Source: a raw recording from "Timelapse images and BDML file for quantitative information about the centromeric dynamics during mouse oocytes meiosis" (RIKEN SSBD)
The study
The authors examine the SUMO pathway at centromeres during mouse oocyte meiosis.

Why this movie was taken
It is one of four stage positions, one oocyte each, from one session filming SUMO2ga, a SUMO2 mutant that cannot be conjugated to proteins. No conjugatable SUMO2 recording is included for comparison. Left: merge of chromatin (magenta, 561 nm) and SUMO2ga (dim green, 488 nm); right: SUMO2ga alone, grey. Labels are inferred to be H2B-mCherry and mNeonGreen-SUMO2ga; there is no kinetochore marker. Live confocal imaging, 40x/1.2 water; the 30 x 30 µm field (0.0853 µm per pixel) is smaller than the cell. 15 frames, 0 to 131.7 min, 9.6 min apart (last step 7.0 min). Time 0 is the first frame; time since meiotic resumption is unknown and no stimulus is recorded. By appearance, filming starts at the germinal-vesicle stage and covers only early meiosis I. Frames are smoothed maximum projections of 10 planes 2.7 µm apart, so depth is lost. Contrast is fixed; the SUMO2ga black level exaggerates brightness differences, and fine mottling is probably noise. No registration or bleach correction; whole-field jumps probably reflect microscope re-centring.

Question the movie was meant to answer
Where is non-conjugatable SUMO2 in the oocyte relative to the chromatin, and does its distribution change over time?

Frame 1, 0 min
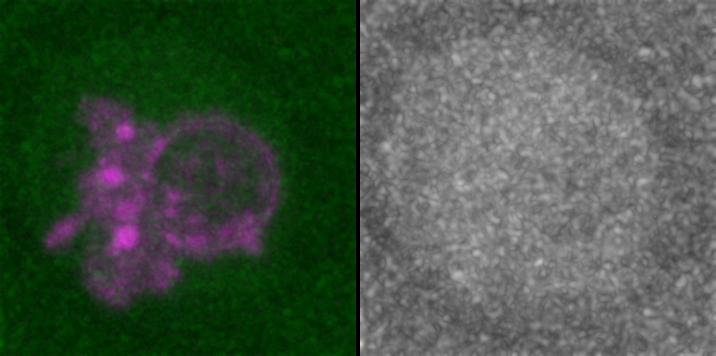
A mouse oocyte stays arrested in prophase of meiosis I with a large nucleus, the germinal vesicle. When meiosis resumes, CDK1 activation breaks down the nuclear envelope and condenses the paired homologues into bivalents for the spindle to capture. SUMO2 normally contributes by being covalently attached to target proteins, including some at centromeres. SUMO2ga cannot form that bond, so it reports where free SUMO2 goes through diffusion, nuclear transport and any non-covalent binding.

The oocyte appears to be still at the germinal-vesicle stage. H2B marks a chromatin shell about 10 µm across, probably wrapped around the nucleolus, which carries little H2B itself. Beside it lies a mass of still poorly resolved chromatin with several dense foci, probably chromocentres where pericentromeric heterochromatin clusters; without a kinetochore marker, centromeres cannot be placed. One short arm of chromatin projects away, and individual bivalents are not yet distinct.

SUMO2ga is diffuse and slightly stronger across a broad, rounded region roughly 20 µm wide that extends well beyond the chromatin. This is probably the nucleoplasm, suggesting an intact envelope and mild nuclear enrichment, although no envelope marker confirms it. SUMO2ga shows no clear concentration on the chromatin or its dense foci, as expected if such accumulation requires conjugation, but this movie alone cannot test that.

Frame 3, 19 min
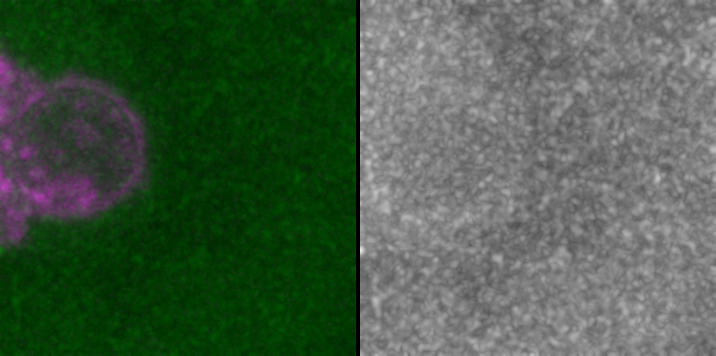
The oocyte still looks to be at the germinal-vesicle stage. The H2B shell keeps its roughly 10 µm diameter, so the presumed nucleolus has not visibly begun to disassemble, and the chromatin beside it has not resolved into bivalents. Within the first 9 min the dense foci shifted slightly and the projecting arm shortened to a nub, probably because chromatin moved or the nucleus turned; foreshortening in projection could look the same. Much of the chromatin now lies outside the field, probably through stage re-centring rather than nuclear migration, so condensation there cannot be followed.

The shifted view exposes more cytoplasm and refines the earlier reading of SUMO2ga. A dimmer zone lies just beyond the shell, and farther out SUMO2ga recovers only about half-way to its level in the nucleoplasm. Both a SUMO2ga-poor perinuclear zone, perhaps crowded with organelles, and real nuclear enrichment therefore contribute to the contrast. Within the nucleus SUMO2ga is dimmer inside the H2B shell, so free SUMO2 is probably partly kept out of the dense nucleolus. It still shows no concentration on the visible chromatin.

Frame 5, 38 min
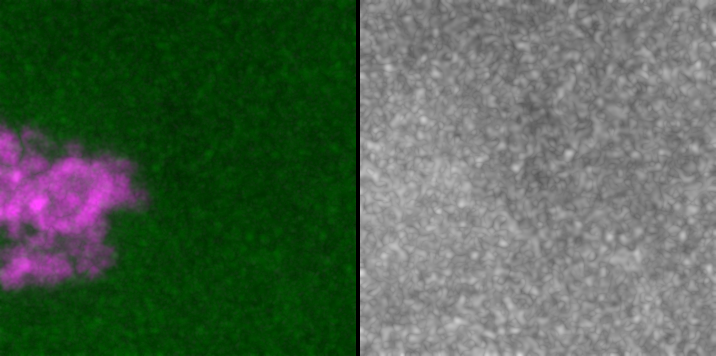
The oocyte has probably undergone germinal vesicle breakdown, most likely between 28 and 38 min, which marks meiotic resumption. At 28 min the H2B shell was still about 10 µm wide and sat inside a rounded SUMO2ga-rich region whose fairly sharp edge lay a few micrometres beyond it. By 38 min that edge is gone, leaving only a shallow gradient toward the chromatin, and the shell has collapsed to a ring about 6 µm across amid brighter, lumpy chromatin.

Together these changes fit CDK1-driven envelope permeabilization, release of much of the nuclear SUMO2ga into the cytoplasm, nucleolar disassembly and condensation toward bivalents. Compaction probably accounts for much of the brighter H2B, although a focus shift could contribute to this and to the edge's disappearance; no envelope marker settles it.

Just before breakdown the nucleus gains SUMO2ga: its lead over the nearby cytoplasm is about 1.7 times as large at 28 min as at 19 min, then falls to about a third of that peak by 38 min. Faster import or an envelope just starting to leak could cause the gain. Binding is not required, because in worm oocytes monomeric GFP also concentrates in the nucleus, probably because organelles fill much of the cytoplasm (PMC11222656). SUMO2ga does not clearly outline the condensing chromatin or its bright foci.

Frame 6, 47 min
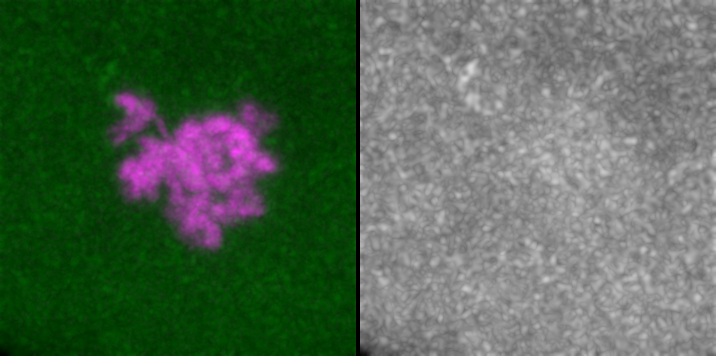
The oocyte's chromosomes appear to be condensing further into a lobed cluster after presumed envelope breakdown. The whole cluster is now back in the field, probably through re-centring, and spans about 14 µm. Blunt H2B lobes replace the lacier margins seen at 38 min, and a small ring about 5 µm across remains, probably chromosomes around the last of the nucleolus. Bivalents still cannot be counted. One outlying clump stays tied to the mass by an H2B thread about 2 µm long; in Drosophila oocytes heterochromatin can form threads between chromosomes (PMC2615114), though whether this link is heterochromatic is unknown.

SUMO2ga stays diffuse, with only a vague rise around the cluster and no nuclear-like edge, supporting breakdown. A new curved patch, a few micrometres long, lies just beyond the outlying clump rather than on it. It could be an envelope or membrane remnant, a microtubule-organizing centre, non-covalent SUMO2ga binding, or an aggregate; whether it persists will help decide.

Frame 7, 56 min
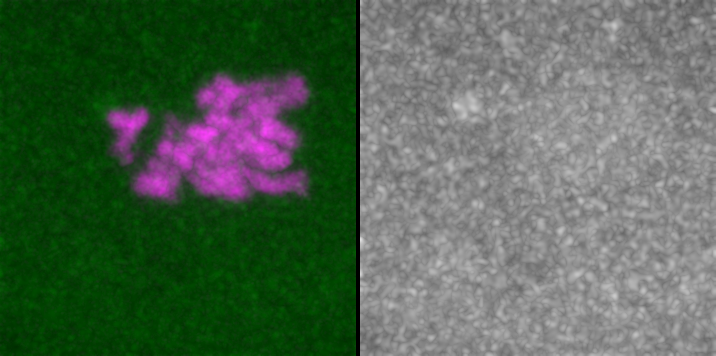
The oocyte's chromosomes are individualizing as condensation proceeds. The small ring has gone and the mass has opened into blunt, rod-like H2B lobes with clefts between them. These are probably bivalents starting to separate, although overlap in projection still prevents a count. The loss of the ring fits the last of the nucleolus dispersing, or chromosomes moving away from its remnant. The main cluster is now about 15 by 11 µm; rotation could contribute to its new outline.

The outlying clump has become a crisper Y shape, probably one or a few bivalents. Its H2B thread is no longer visible, so the link may have resolved, thinned below detection or turned out of view.

SUMO2ga remains slightly higher across the main cluster as a whole but does not follow its lobes, so this looks like a property of the region rather than of the chromatin. Its patch persists, now more compact at about 2.5 µm, and meets the clump's outer tip in projection. Staying beside the clump as both shifted makes noise unlikely and suggests a physical association. A membrane remnant, a microtubule-organizing centre, non-covalent binding or an aggregate all remain possible.

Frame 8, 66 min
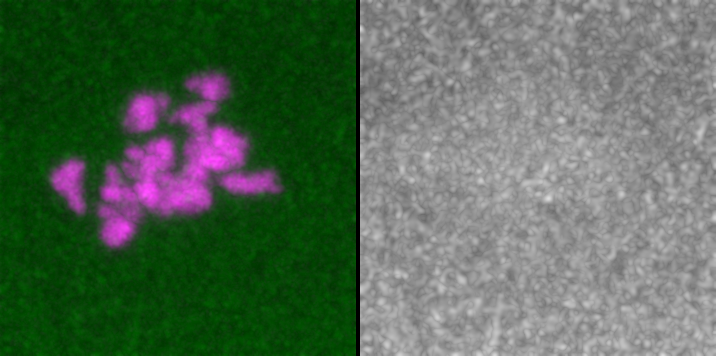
The oocyte's bivalents are individualizing and moving apart, roughly 28 to 38 min after presumed envelope breakdown; control mouse oocytes individualize theirs in under an hour (PMC4501430). The H2B mass has opened into separate bodies with cytoplasm between them, including a rod about 5 µm long at one side and two rounded clumps at the opposite edge, each probably one or a few bivalents. The whole set also turns by about 20 degrees, the outlying clump and the rod moving the same way around the centre, so part of the main group's change in outline is rotation. The area enclosing all the chromosomes nevertheless grows by about 15%, so they have spread as well. The core still overlaps too much to count. In mouse oocytes an early mass of microtubules without poles helps separate chromosomes in this way (PMC4501430); here microtubules are unlabelled, so that is inference, as is condensin-driven resolution of the links.

The outlying clump, now more wedge-shaped, remains apart with no visible thread.

SUMO2ga stays diffuse, slightly higher around the chromosomes, without outlining them. Its patch beside the clump is no longer distinguishable; it may have dispersed or slipped between sampled planes, so the lasting association I suggested at 56 min is now less supported.

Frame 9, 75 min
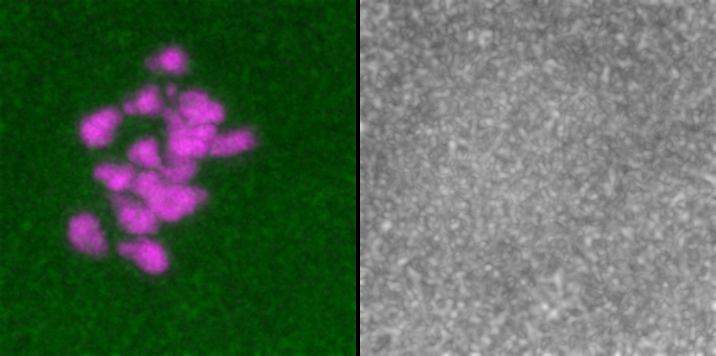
The oocyte's bivalents keep individualizing while the whole set turns and stretches. The rod, the outlying clump and the outermost bodies all shift the same way around the centre, mostly by about 25 to 30 degrees, and largely keep their neighbours. That fits rotation of a shared scaffold or surrounding cytoplasm better than independent wandering, though turning of the whole oocyte is equally possible. Rotation in the image plane cannot explain the bodies at opposite ends moving from about 14 to 17 µm apart, so there is probably real spreading (tilt could contribute), while rod and outlying clump stay about 15 µm apart. Early microtubules may be driving both, unseen here.

H2B now resolves about a dozen compact bodies with narrow clefts between many of them. Mouse oocytes have 20 bivalents, so several must still overlap in projection. The outlying clump has rounded from wedge to oval, through condensation or turning.

SUMO2ga remains diffuse, marks none of these newly exposed bodies, and its patch has not returned, so that association looks transient at best.

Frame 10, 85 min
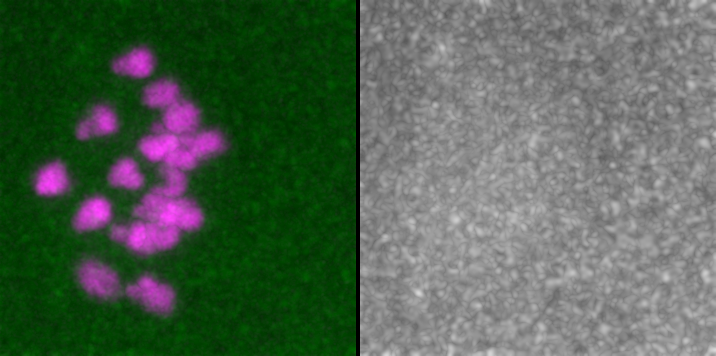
The oocyte's bivalents continue to disperse as the set turns further in the same direction. If bodies are matched by their neighbours, most shift about 10 to 40 degrees around the centre, so rotation is not perfectly rigid and local movements probably contribute. Opposite ends move from about 16.5 to 19.5 µm apart, and the group also widens across that axis. Expansion both ways supports real spreading over in-plane rotation, though tilt may add to it.

H2B now resolves about fifteen bodies, including seven well isolated ones; several of the 20 expected bivalents must still overlap. Those on one side have pulled clear, while the rest remain in a crowded column. Growing microtubules could push chromosomes outward, as in other mouse oocytes, but this asymmetry could also come from viewing a three-dimensional arrangement in projection.

SUMO2ga still enters the gaps diffusely and marks neither isolated bivalents nor the column, so individualization exposes no hidden chromosomal accumulation at this sensitivity.

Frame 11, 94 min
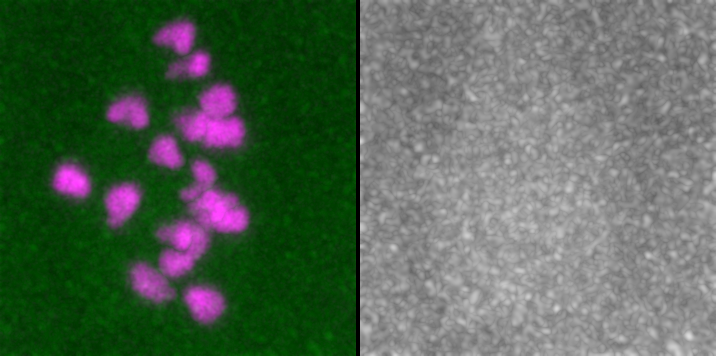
The oocyte's bivalents are still dispersing, about 55 to 65 min after presumed breakdown, but the spreading is now mainly along one axis. The opposite ends move from about 19.5 to 22.5 µm apart, while the width stays near 16.5 µm. Rotation continues in the same direction but slows to under about 10 degrees.

The crowded column is breaking up. A gap opens near its middle, one body detaches toward the end of the group, and H2B resolves about sixteen bodies, still fewer than 20. Several isolated bodies change outline, one into a chevron and another into a teardrop, perhaps by tilting or early microtubule pulling. Microtubules pushing arms outward could elongate the set; in other oocytes chromosomes then gather into a belt around the forming spindle, but this projection cannot show whether that has begun.

SUMO2ga rises faintly and broadly across the chromosome region without outlining any bivalent, possibly because organelles are excluded there.

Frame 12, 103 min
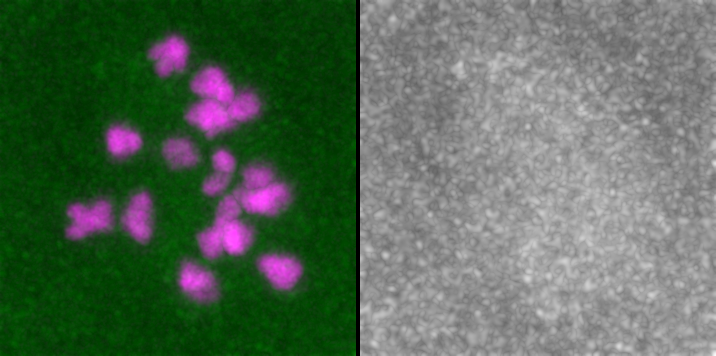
The oocyte's bivalents are still individualizing, but they are rearranging rather than simply spreading. The group shortens from about 22.5 to 20.5 µm between its opposite ends while widening by about 2 to 2.5 µm, so the one-axis elongation I noted at 94 min did not persist; tilt in projection could explain part of both. Most identifiable bodies turn together by roughly 15 to 20 degrees, so the slowing of rotation was temporary.

Within that shared turn, neighbours rearrange. A two-lobed body separates from the crowded column, while one near the far end appears to join its neighbours. The outermost isolated body changes from a compact oval to a notched X, probably a bivalent turning to reveal its arms. Growing microtubules may be reorganizing the chromosomes, but no clear belt or aligned plate has formed.

SUMO2ga keeps its faint, broad rise and roughly follows the turned chromosome group, favouring a real regional difference over noise. It still outlines no bivalent, so organelle exclusion or weak enrichment around a forming spindle both remain possible.

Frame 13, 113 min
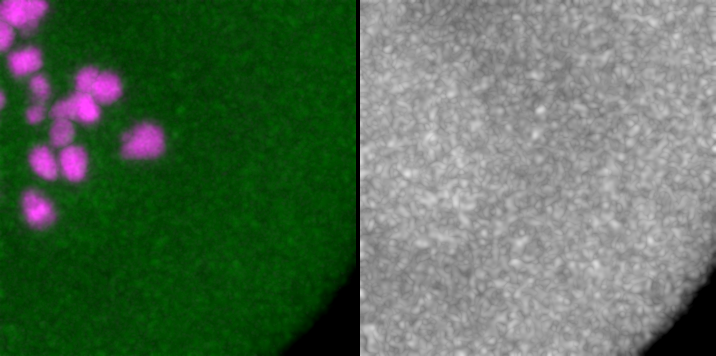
The oocyte's bivalents are still individualizing, about 75 to 85 min after presumed envelope breakdown. One crowded H2B knot has opened: two brightly labelled bodies that touched at 103 min are now separate ovals with a clear cleft, their centres moving from about 2 to 2.5 µm apart, and a dimmer body still sits beside them. By tentative neighbour matching, one isolated bivalent swings around the group and moves from about 7 to 10.5 µm from its former edge neighbour, while that neighbour barely changes place relative to the opened knot. Local movements, perhaps microtubule-driven, therefore add to any continuing turn. Part of the group lies outside the re-centred field, so overall spread and plate formation cannot be judged.

The view reaches the oocyte surface, about 20 µm beyond the isolated bivalent. SUMO2ga fills the cytoplasm to this edge without a clear cortical rim. It stays slightly higher around the chromosomes, dips beyond them, then rises again peripherally, so the perichromosomal rise noted earlier is not unique and may reflect regional organelle exclusion. No visible bivalent is outlined.

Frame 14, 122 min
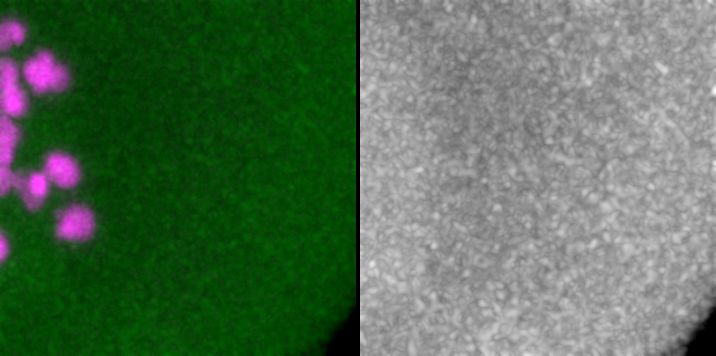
The oocyte's bivalents remain separate bodies, and the set has probably turned back. A turn of about 30 degrees, opposite to the earlier rotation, brings most of the bodies still in view into register; with much of the group outside the field this is likely rather than certain. The bivalent that stood alone at 113 min is then a rounded body of about the same H2B content, now about 5 µm from its nearest neighbour centre. It is still the body closest to the oocyte surface, about 23 µm from it against about 20 µm before, so the group has probably turned or drawn inward rather than only being displaced by re-centring. A reversal argues against one steady motor-like rotation; a roll of the oocyte or its cytoplasm, or shifting microtubule forces, could produce it, and tilt could contribute.

One intensely labelled body touches an oval neighbour and has a fainter H2B tail toward the crowded chromosomes, either a stretched bivalent or overlap in projection. Much of the group is outside the field, so its apparent column cannot be read as a forming belt.

SUMO2ga again dips in a broad zone beyond the chromosomes and rises toward the periphery, supporting a persistent cytoplasmic pattern. It still outlines no bivalent.

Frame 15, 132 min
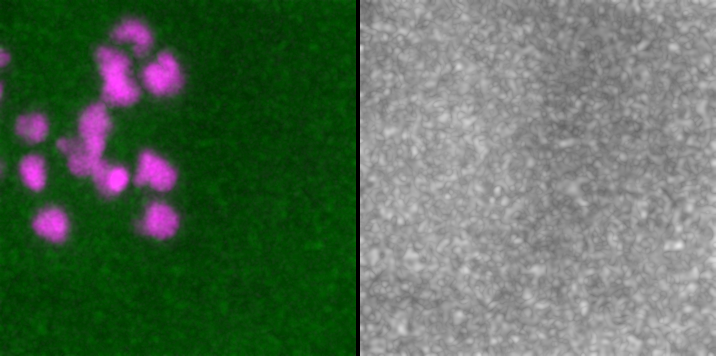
The oocyte's bivalents are still individualized and unaligned, about 95 to 105 min after presumed envelope breakdown. Most keep their neighbours as the set turns together by roughly 10 to 15 degrees, opposite to the rotation seen up to 113 min; the two outer bodies stay about 8 µm apart. A shared scaffold such as an early spindle, turning cytoplasm or a roll of the whole oocyte would explain the common movement, and this clear reversed turn fits a roll or drift better than a steady drive in one direction.

One local change stands out: the intensely labelled body and its oval neighbour separate from about 2.4 to 3.2 µm between centres, and the oval becomes a notched wedge, through tilting or microtubule pulling. The bright body's H2B tail persists, so contact is more plausible, though overlap remains possible.

More of the group is in view, with bodies on both sides of a crowded central chain. This is no aligned plate, as expected so early in mouse meiosis I.

SUMO2ga stays broadly higher around the chromosomes, nearly as high in the gaps as on the bodies, and the dip beyond them keeps its relative position. Across the movie, SUMO2ga loses most but not all of its mild nuclear enrichment at breakdown, keeps a weak rise over the chromosome region that later strengthens, and shows no clear accumulation on individual chromosomes.

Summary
A mouse oocyte resumes meiosis by dismantling its germinal vesicle and condensing paired homologues into bivalents, which a self-assembling spindle then captures. From 0 to 28 min, H2B showed a shell about 10 µm across, probably around the nucleolus, inside a SUMO2ga-rich region that was probably nucleoplasm and whose enrichment peaked at 28 min. Between 28 and 38 min that region lost its edge and the shell collapsed to about 6 µm, fitting CDK1-driven envelope breakdown. Chromatin condensed into a lobed cluster by 47 min, and the last ring had gone by 56 min. From 66 to 94 min the bivalents separated and dispersed, with the set reaching about 22.5 µm in length and about sixteen of 20 expected bodies resolved. From 56 to 113 min they also turned together, by about 100 degrees in all, then turned back from 113 to 132 min. They rearranged locally as well, perhaps through early microtubule forces. No aligned plate was visible by 132 min, with some of the group outside the field. After breakdown, SUMO2ga stayed diffuse but remained slightly higher around the chromosomes.

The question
The movie answers this partly. SUMO2ga is diffuse and mildly enriched in the nucleus, dimmer in the presumed nucleolus. Its nuclear lead rises about 1.7-fold between 19 and 28 min, then falls to about a third of that peak by 38 min; the three sister oocytes show the same peak just before breakdown. Enrichment is not lost altogether: a broad rise over the chromosome region persists, weakest at 56 to 66 min and about twice as strong at 103 min. It fills the gaps between bivalents almost as strongly as the bivalents themselves (75, 103 and 132 min). Two of the sisters show a slight excess that follows the chromosomes, so a weak pool there, or at centromeres, cannot be excluded: the signal is dim and projected, and no kinetochore marker is present. Small free proteins concentrate in worm oocyte nuclei without a known binding site (PMC11222656), so nuclear enrichment need not mean SUMO2-specific binding. Without conjugatable SUMO2, these oocytes cannot show that conjugation is what chromosomal accumulation requires.

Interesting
1. A SUMO2ga patch appeared beside the outlying chromatin clump at 47 min, moved with it to 56 min and was indistinguishable by 66 min. Sister oocytes have similar patches beside the chromosomes or the nuclear margin, in some already before breakdown. They could be envelope remnants, non-covalent binding, aggregates or microtubule-organizing centres, which stretch along the envelope and fragment at this stage (PMC4501430). I am confident the patch is real, but not of its identity. Test with pericentrin, lamin and membrane markers, finer z-steps and a SUMO2ga mutant unable to bind SUMO-interacting motifs.

2. SUMO2ga was broadly higher around the chromosomes and lower in a zone beyond them, clearest from 94 to 132 min and stronger still in one sister. Mitochondria gather around the forming mouse spindle over 2 to 3 h after breakdown (PMC6959240), and organelles kept outside could displace soluble protein. Confidence is high for the pattern, low for the cause. Test with free mNeonGreen, mitochondrial or ER dyes and a tubulin marker.

3. The bivalents turned mostly as a set from 56 to 113 min, then reversed. Sister oocytes hardly turned in the intervals compared, so a roll of this oocyte or its cytoplasm is more likely than a drive common to all, though a moving spindle scaffold remains possible. Confidence is good for the turning and for the reversal at 132 min, moderate for its start by 122 min, low for the mechanism. Test with 3D kinetochore tracking, cortical landmarks and nocodazole.

